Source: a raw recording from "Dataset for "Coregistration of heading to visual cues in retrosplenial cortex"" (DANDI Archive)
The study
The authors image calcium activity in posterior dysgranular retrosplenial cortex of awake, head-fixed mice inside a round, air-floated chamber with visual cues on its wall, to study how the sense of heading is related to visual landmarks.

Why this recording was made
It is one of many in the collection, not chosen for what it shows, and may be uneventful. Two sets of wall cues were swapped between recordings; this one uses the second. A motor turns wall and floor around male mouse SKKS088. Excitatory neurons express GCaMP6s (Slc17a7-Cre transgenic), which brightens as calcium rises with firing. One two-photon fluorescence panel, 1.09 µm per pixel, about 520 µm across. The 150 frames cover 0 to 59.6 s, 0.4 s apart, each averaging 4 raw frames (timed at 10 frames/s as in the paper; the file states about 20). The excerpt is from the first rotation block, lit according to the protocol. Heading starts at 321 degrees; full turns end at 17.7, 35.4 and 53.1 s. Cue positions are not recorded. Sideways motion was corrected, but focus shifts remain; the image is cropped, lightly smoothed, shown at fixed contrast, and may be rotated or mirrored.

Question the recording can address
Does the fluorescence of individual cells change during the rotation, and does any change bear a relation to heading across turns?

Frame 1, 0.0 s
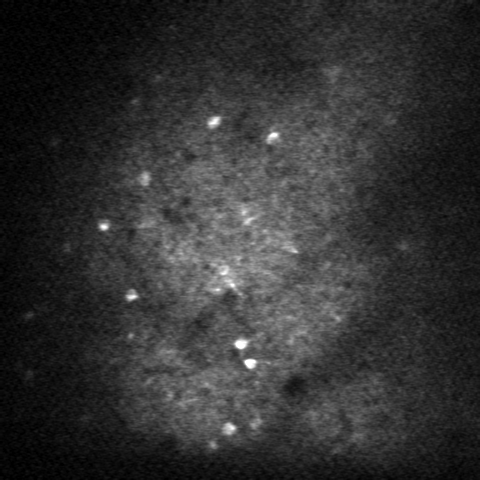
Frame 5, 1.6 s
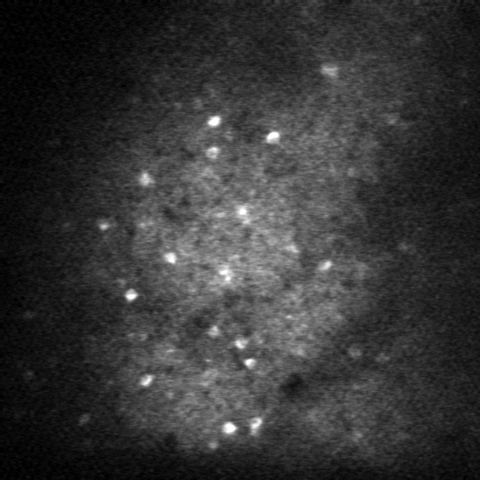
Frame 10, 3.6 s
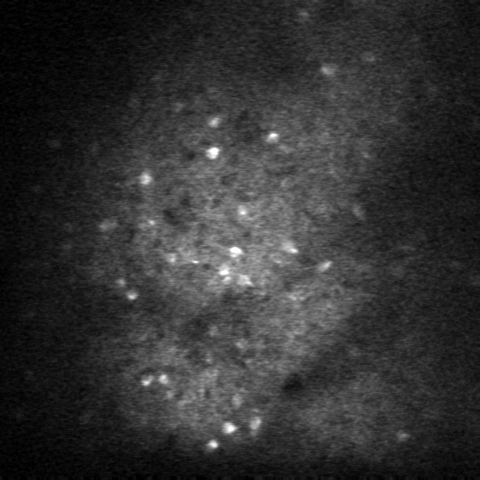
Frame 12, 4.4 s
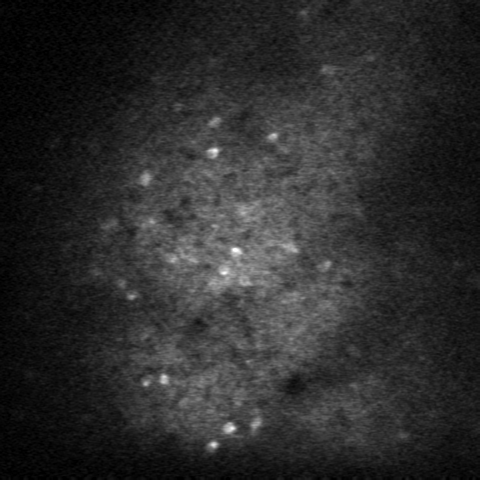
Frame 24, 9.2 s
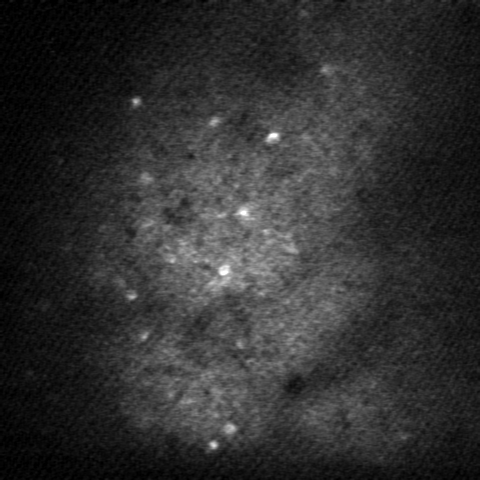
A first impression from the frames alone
An overlooked heading candidate: the lower below-centre neuron lights around the end and start of each turn. Seen: this soma is very bright at 0.0 s and fading at 1.6 s (0-33 degrees from the start). It is only a faint outline at 16.8-18.4 s (342-14 degrees). It is clear at 34.0-35.6 s (332-4 degrees) and again at 50.8-54.4 s (313-26 degrees). It is absent or nearly so in most sheet frames in between, including 11.6, 13.6 and 28.8 s, when its upper partner is bright. The notes recorded only the first and third episodes, and the summary did not list this cell as a candidate. Inference: recurrence around one chamber angle at all four turn boundaries could reflect a landmark-related response of very different strength per pass. The turn-one episode is weak, faint outlines also appear at 6.8, 37.2 and 44.0 s, and the cell was picked out by eye among many.

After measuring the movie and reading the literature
Neuron brightens on three of four passes
One mouse neuron glowed near the same chamber angle at the start of the clip and at the end of the second and third turns, but gave no distinct signal after the first turn and stayed quiet in two other recordings of the same patch, so it may be a heading cell or a coincidence picked from many cells.

What fails comes first. The proposed recurrence at all four turn boundaries is three of four, and only two of those are whole events inside the clip. After the first turn the cell stays within its ordinary low-level range: its mean there is matched by 6 of 33 quiet windows, and its faint outline is no brighter than one seen near 91 degrees. In two of two movies where I could find the same brain patch, the site does not respond near 321 degrees, although an event of equal size would have been obvious in the one sharing the cue set. Depth or day may differ.

What is seen is a single excitatory neuron in mouse retrosplenial cortex with real calcium transients. It is very bright and fading as the clip opens at 321 degrees, then peaks at 328 degrees (35.6 s) and 317 degrees (52.8 s). The same soma lights each time, and its bright upper neighbour is in the opposite state at 29.6 and 52.8 s.

Is this heading tuning? Considered alone, the recurrence reaches p of about 0.02-0.07. But the cell was picked by eye and ranks 19th of 163, with a corrected q near 0.4. Simulated cells that respond on all three turns pass this test more than 90% of the time at comparable brightness; those missing one turn pass only 16-24% of the time, and cells with two events at random angles reach p<=0.06 in 5%. A clip of 3.4 turns therefore cannot separate an unreliable heading cell from coincidence.

The opening episode also falls in the largest population burst, with 28% of cells in their top decile, so arousal or movement may have shaped it. Against that as the whole story, the cell was at its dimmest during the burst at 21.6 s. Focus shift, bleaching and frame averaging do not explain seconds-long, single-cell rises with a steady surround; that averaging cannot do so is inference. Excerpting hides when and at what angle the first event began.

The cause is untested: there was no later block, darkness block or behaviour record to consult. The nearest paper, the source itself, reports that about 14% of such neurons are heading-tuned under chamber rotation and demands reliability across turns. Retrosplenial tuning less stable than thalamic tuning is also in print. If this is a heading cell, it is an ordinary, inconsistent one. I give 35% to genuine tuning, 45% to coincidence and 20% to shared state.

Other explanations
1. Chance recurrence picked among many cells (0.45). For: BH q 0.38-0.45; one missed pass; 10 of 163 ROIs have an equally good pair of turns; no repeat in 2 of 2 movies; two random-angle events give p<=0.06 in 5.4% of simulated cells, about 9 expected among 163 if all were so active (inference). Against: three alignments within about 11 deg.

2. Shared state, such as arousal or movement (0.20). For: the clip-start episode falls in the largest population burst (28% of ROIs in their top decile over about 3.2 s); 14% do so around 52.8 s. Population peaks at 2.8, 21.2, 38.4 and 52.4 s are weakly turn-periodic (own p=0.11). Against: correlation with the population 0.37, or 0.21 after the start; the cell is at its minimum in the 20-22 s burst (-111 at 21.6 s); p=0.022 with the population removed. No behavioural record exists to test it.

3. Focus shift or bleaching (under 0.05). For: background texture correlates 0.69-0.94 between 2-s blocks and drifts slowly; the soma is crescent-shaped in weak frames. Against: net signal rises about 4-7-fold within 2-3 s and then decays, ring stable, footprint unchanged.

4. Spill from a neighbour (under 0.03). Against: opposite states at 29.6 and 52.8 s; footprint centroids within 0.5 px.

5. Scanner or checkerboard pattern (under 0.02). It appears around 13.6-15.2 and 42-47 s, outside the three episodes; it may inflate the 44.0 s outline (frame 111).

6. Making of the clip. Averaging 4 frames, 0.7 px smoothing and rigid shifts cannot create seconds-long single-soma events (inference). Fixed contrast clips the first 2 s. Excerpting does matter: the clip starts after the first event began, so its onset angle is unknown, and it holds only about 3.4 turns.

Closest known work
Nearest: PMC10082791 (Sit and Goard 2023; opened): same preparation and dataset; heading cells under chamber rotation and remapping with new cues. Differs: tuning averaged over many turns with reliability criteria; our cell has about 3.4 turns and one failed pass. Left as new: only the pass-to-pass inconsistency of one cell, which is unproven as tuning.

PMC10932540 (coordinated HD in ADn and RSC; opened, passages read): RSC HD coding is modest (about 12% of units), preferred directions less stable than in thalamus (r 0.79 vs 0.93). Same: weak RSC tuning with some variability. Differs: tetrodes, cue rotation, stability across segments rather than per pass.

Abstract only, not opened:
PMC7064342: visual cues anchor most task-active RSC neurons in head-fixed mice. Differs: a learned virtual track, not chamber heading.
PMC6124005: RSC and postsubicular HD cells with landmarks in rats. Differs: freely moving, electrodes.
PMC8823706: visual input raises the gain of RSC angular-velocity cells. Differs: velocity, not heading.
PMC13278330: cortical spatial tuning drifts over days, a possible reason for no repeat. Differs: days, not turns.

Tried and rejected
- Spill from the upper partner: rejected by opposite states and footprint.
- Focus or bleaching as sole cause: rejected by kinetics, stable ring, same footprint.
- Population signal as sole cause: rejected by regression and by the dim 21.6 s reading; the clip-start episode remains confounded.
- A distinct event at the end of turn 1: not supported.
- First affine registration gave no output; replaced by a check.
- A check, a second detection, placed this ROI 4 px low (p=0.165) and was not used for the verdict. Cells at p<0.05 were 14 of 94 in the main movie and 5-7.5% in the other five; no ROI in any of six movies survived BH at 0.1.
- Positive control: injected cells active on all three turns are found at p<=0.05 in 92-97% of trials at 1000-1600 units, but only 16-24% if one turn fails. The test is therefore blind to cells as inconsistent as this one, which is why the verdict is 'cannot tell'.

